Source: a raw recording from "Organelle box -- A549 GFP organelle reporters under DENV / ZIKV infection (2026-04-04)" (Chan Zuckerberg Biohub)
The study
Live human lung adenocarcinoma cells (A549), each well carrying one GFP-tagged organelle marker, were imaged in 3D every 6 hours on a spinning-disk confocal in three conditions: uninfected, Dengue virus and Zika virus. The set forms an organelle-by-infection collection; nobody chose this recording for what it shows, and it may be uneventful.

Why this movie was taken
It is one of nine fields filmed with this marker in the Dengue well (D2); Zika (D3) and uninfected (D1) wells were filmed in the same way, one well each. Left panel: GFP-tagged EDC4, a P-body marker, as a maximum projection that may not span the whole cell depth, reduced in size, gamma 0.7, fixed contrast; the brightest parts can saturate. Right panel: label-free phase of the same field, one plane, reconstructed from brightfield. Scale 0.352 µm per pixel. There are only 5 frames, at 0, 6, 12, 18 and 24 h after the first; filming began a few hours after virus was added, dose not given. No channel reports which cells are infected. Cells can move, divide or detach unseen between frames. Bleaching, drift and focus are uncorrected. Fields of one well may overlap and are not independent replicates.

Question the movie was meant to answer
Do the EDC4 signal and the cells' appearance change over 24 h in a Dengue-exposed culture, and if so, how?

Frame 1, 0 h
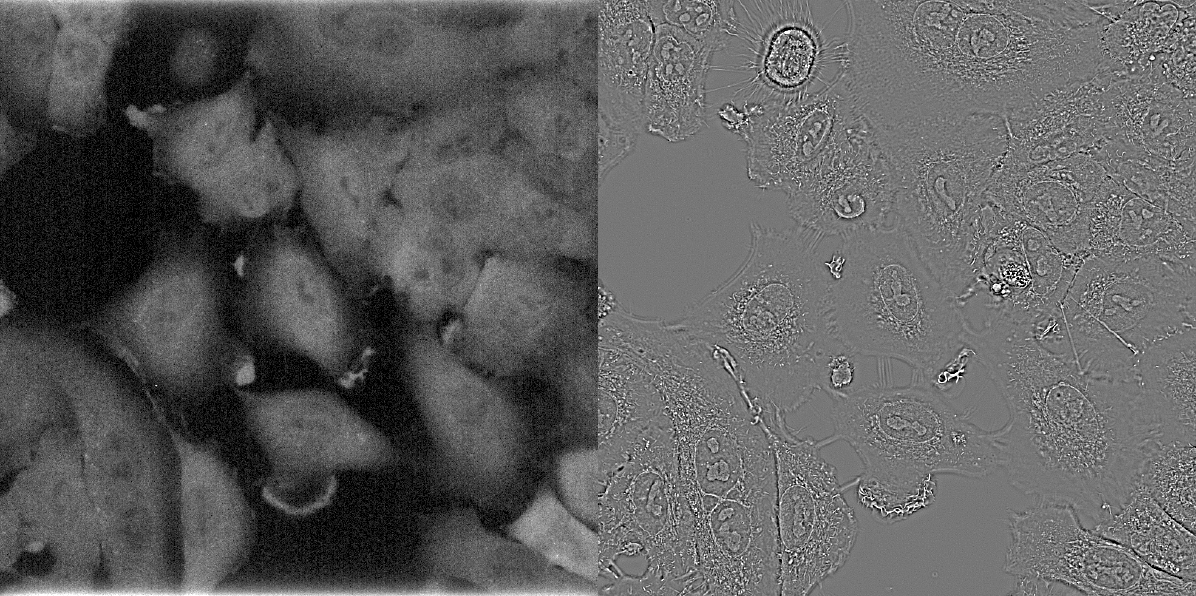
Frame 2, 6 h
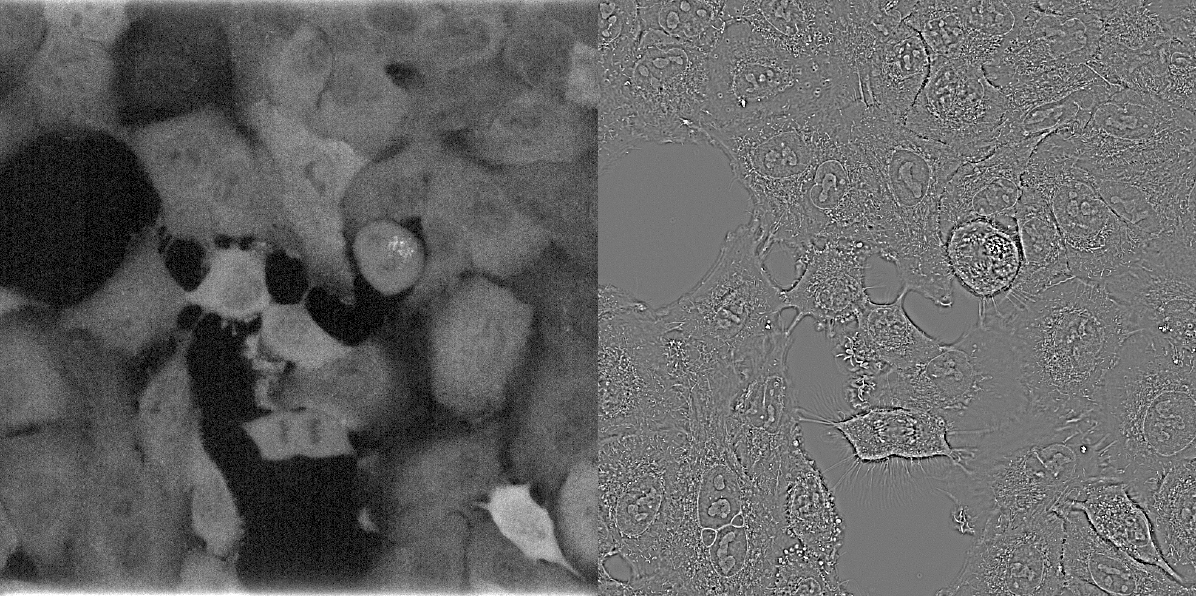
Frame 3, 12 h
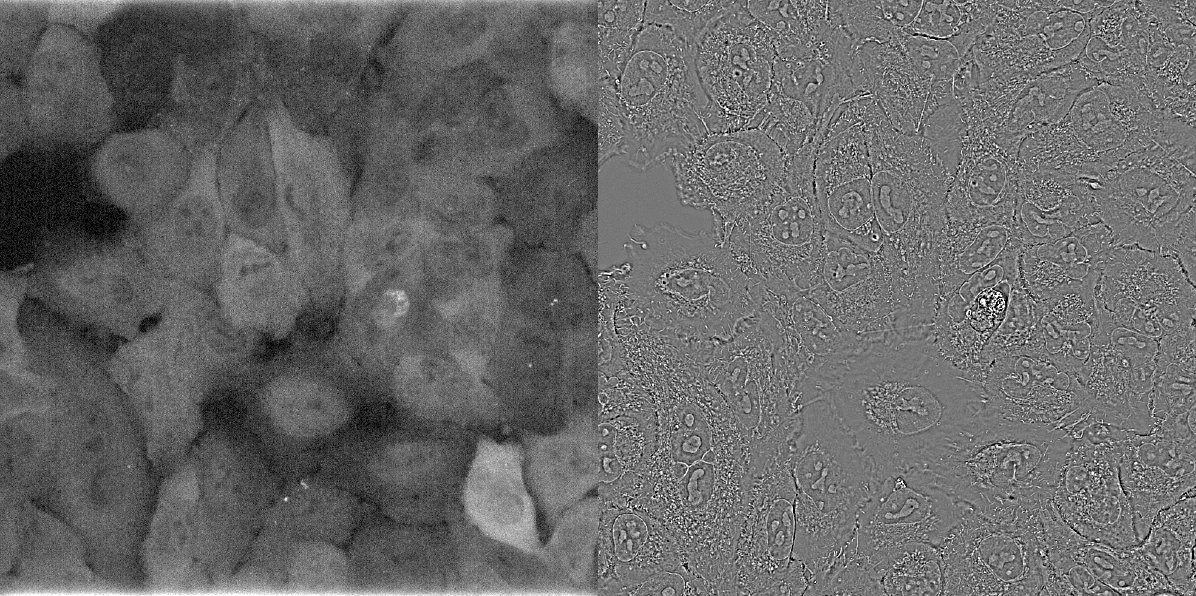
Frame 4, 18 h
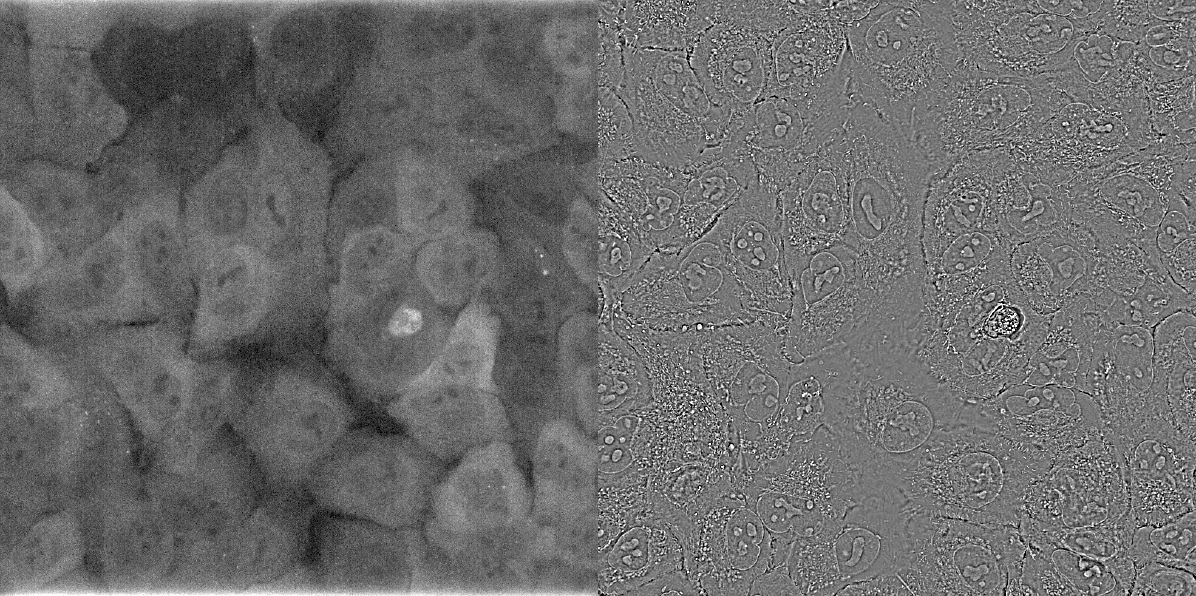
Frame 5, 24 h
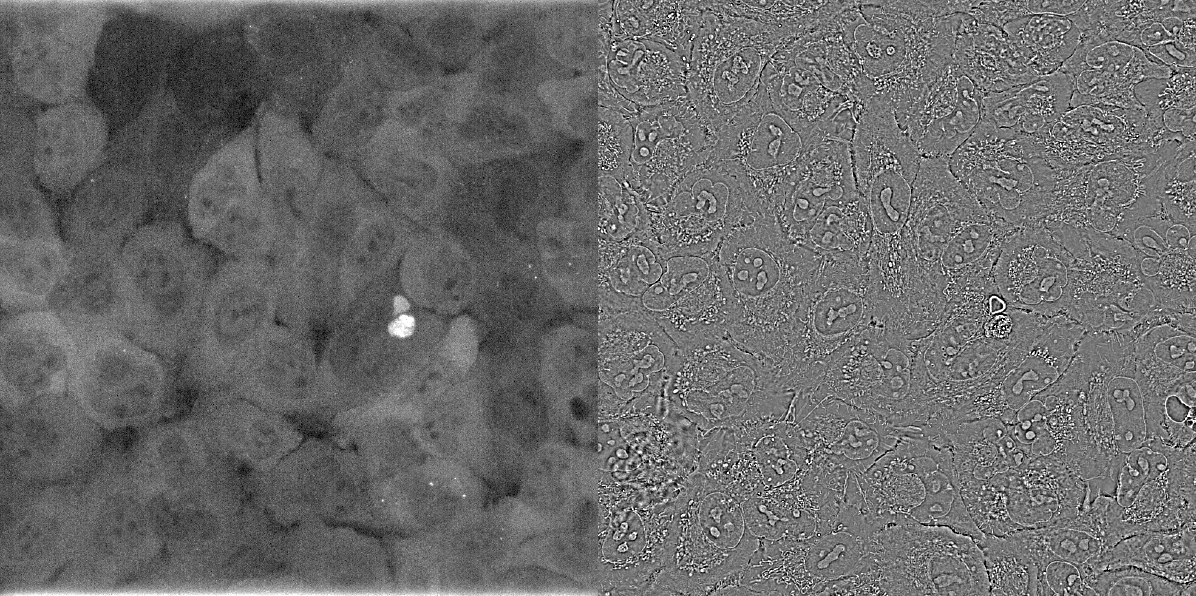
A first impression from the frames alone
Persistent inclusion rounds up, brightens in the EDC4 channel and lies beside a smaller smooth fragment by 24 h. The body is partly lined with bright material at 12 h, rounder and brighter at 18 h, and partly saturating at 24 h, while diffuse EDC4 around it hardly changes. GFP in an acidified phagolysosome should normally dim. A rise therefore suggests accumulating autofluorescence, a non-acidified compartment, concentration of cargo by compaction, or capture of host EDC4 on its surface. The smaller body beside it at 24 h could be a shed fragment, a second engulfed piece or an unrelated particle. Uptake was not seen, and the projection cannot prove that the body is inside the cell.

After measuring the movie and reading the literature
A dead-cell remnant shrinks and brightens
In one of six movies, a single body that looks like a dead-cell remnant in or on a living cell shrank and grew about three times brighter than its surroundings over 12 hours; shrinkage could explain much of this, but a real gain in signal is not excluded.

Dead cells in a sheet are often engulfed and digested by neighbours. Does an inclusion in this dengue-exposed field really gain EDC4-GFP signal?

Missing first: there is no z-stack, empty channel, pH or membrane marker, and the 24 h peak is saturated. Position, identity of the fluorescence and mechanism are therefore untested.

What is seen, in 1 body in 1 of 6 movies: it shrinks from 159 to 98 to 68 µm2 at 12, 18 and 24 h while its mean rises from 1.5 to 1.9 to at least 3.3 times local background, with 27% of pixels saturated at the end. Background stays flat. Random placements of the outlines just fail to reach the 12 h value and clearly fail later. A smaller smooth body lies beside it at 24 h, unsaturated, 2.4 times background.

A granular patch with puncta is present in a rounded cell at 6 h, and a granular patch without GFP excess at 0 h. Identity with the later body is not shown.

Could compaction suffice? Intensity times volume, background-subtracted, is 0.92 of its 12 h value at 18 h (0.65-1.27 for a 10% radius error), consistent with constant content. At 24 h it is 1.33 (0.94-1.84), about 1.5 with the small body; from 18 to 24 h it rises 1.45-1.65 fold. Unsubtracted, it falls to 0.69 and 0.65. Area times excess about doubles. The measures disagree, and if the 6 h patch is the same body its growth to 12 h runs against compaction. I put condensation of a dead, probably engulfed remnant at about 50%.

The projection matters: a maximum projection records peak local signal, not summed signal, so condensation, entry into the projected depth or better focus could each produce brightening without any gain. The body also shrinks in phase, which focus in GFP alone would not give. Fixed contrast and flat background exclude display scaling.

Five other movies show no repeat of the time course. ZIKV_7 has one bright granular corpse at 24 h where a puncta-rich cell had stood. Two granular inclusions, in uninfected_7 and ZIKV_7, show no matching GFP feature by eye, though ring values are noisy (+57, +3, +11). Bright compact debris was measured without virus in uninfected_4. Nothing ties the event to dengue.

Dimming would be expected in an acid vacuole, but concentration can mask partial quenching, so pH cannot be read here. Autofluorescence, a known confounder, stays open. Neither the record nor any paper found reports this.

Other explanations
1. Rising autofluorescence, about 15%. For: the rise from 18 to 24 h exceeds compaction; bright puncta of unknown nature exist in rare cells of DENV_7 and ZIKV_7 from 0 h, and in ZIKV_7 a corpse full of bright granules lies at 24 h where such a cell stood (6 h gaps). Against: 2 granular inclusions have no matching GFP feature by eye (uninfected_7 at 12-18 h, ZIKV_7 at 0-6 h). Their ring values are +57 and +3 in uninfected_7 and +11 at 6 h in ZIKV_7; the +57 I attribute to a bright cell beside a dark gap, so this control is visual. Untested without an empty channel.
2. Real capture of host EDC4 on or in the body, about 10%. For: rise from 18 to 24 h, and bright material along one side at 12 h. Against: fills the body by 18-24 h; host diffuse signal flat.
3. Body above the sheet, or entering the projection or focus range, about 20%. For: projection depth unknown. Against: it shrinks in phase as well, and nuclei bend round it. It moves about 21 px (7 µm) from 12 to 18 h and about 5 px later; drift was not measured.
4. The rounded 6 h cell itself died and collapsed, instead of carrying an engulfed body, about 5% as a separate account of origin; untested at 6 h spacing.
Vacuole pH: the rise proves neither neutral nor acid pH. Small body: fragment, second piece or unrelated particle cannot be separated.

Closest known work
Nearest opened: PMC7822940 (passages). Same: dying cells inside epithelial cells over hours. Differs: pH by keima, vacuole pH falls; no intensity-and-volume course of tagged cargo in the passages read. Left as new here: one example of a remnant whose EDC4-GFP channel brightens while it shrinks, with no mechanism shown. PMC6032295 (passages opened): EGFP pKa about 6.0 and lysosomal loss, supporting the expectation of dimming. PMC10624656 (passages opened): lipofuscin-like autofluorescence confounds engulfment studies in microglia, not A549. PMC6695441 (passages opened): non-professional phagocytosis in cell lines; no intensity course and no A549 in the passages returned. PMC4922577 (passages opened): corpse processing in Drosophila follicle epithelium; no matching intensity result. PMC3430301 (abstract only): apoptotic volume decrease. PMC10907354 (abstract only): crescent host nucleus and large vacuole in entosis.

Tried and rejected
Threshold masks missed the dim part at 12 h and merged both bodies at 24 h, giving an apparent fourfold content rise; replaced by phase outlines. Fixed-radius sums mixed in the second body. The phase-texture screen over six movies mostly caught ordinary perinuclear granules and gave ring excesses distorted by neighbouring gaps, so no per-condition rate is claimed. The search on entosis and failed division was refused for lack of quota, so a multinucleate host is not claimed.

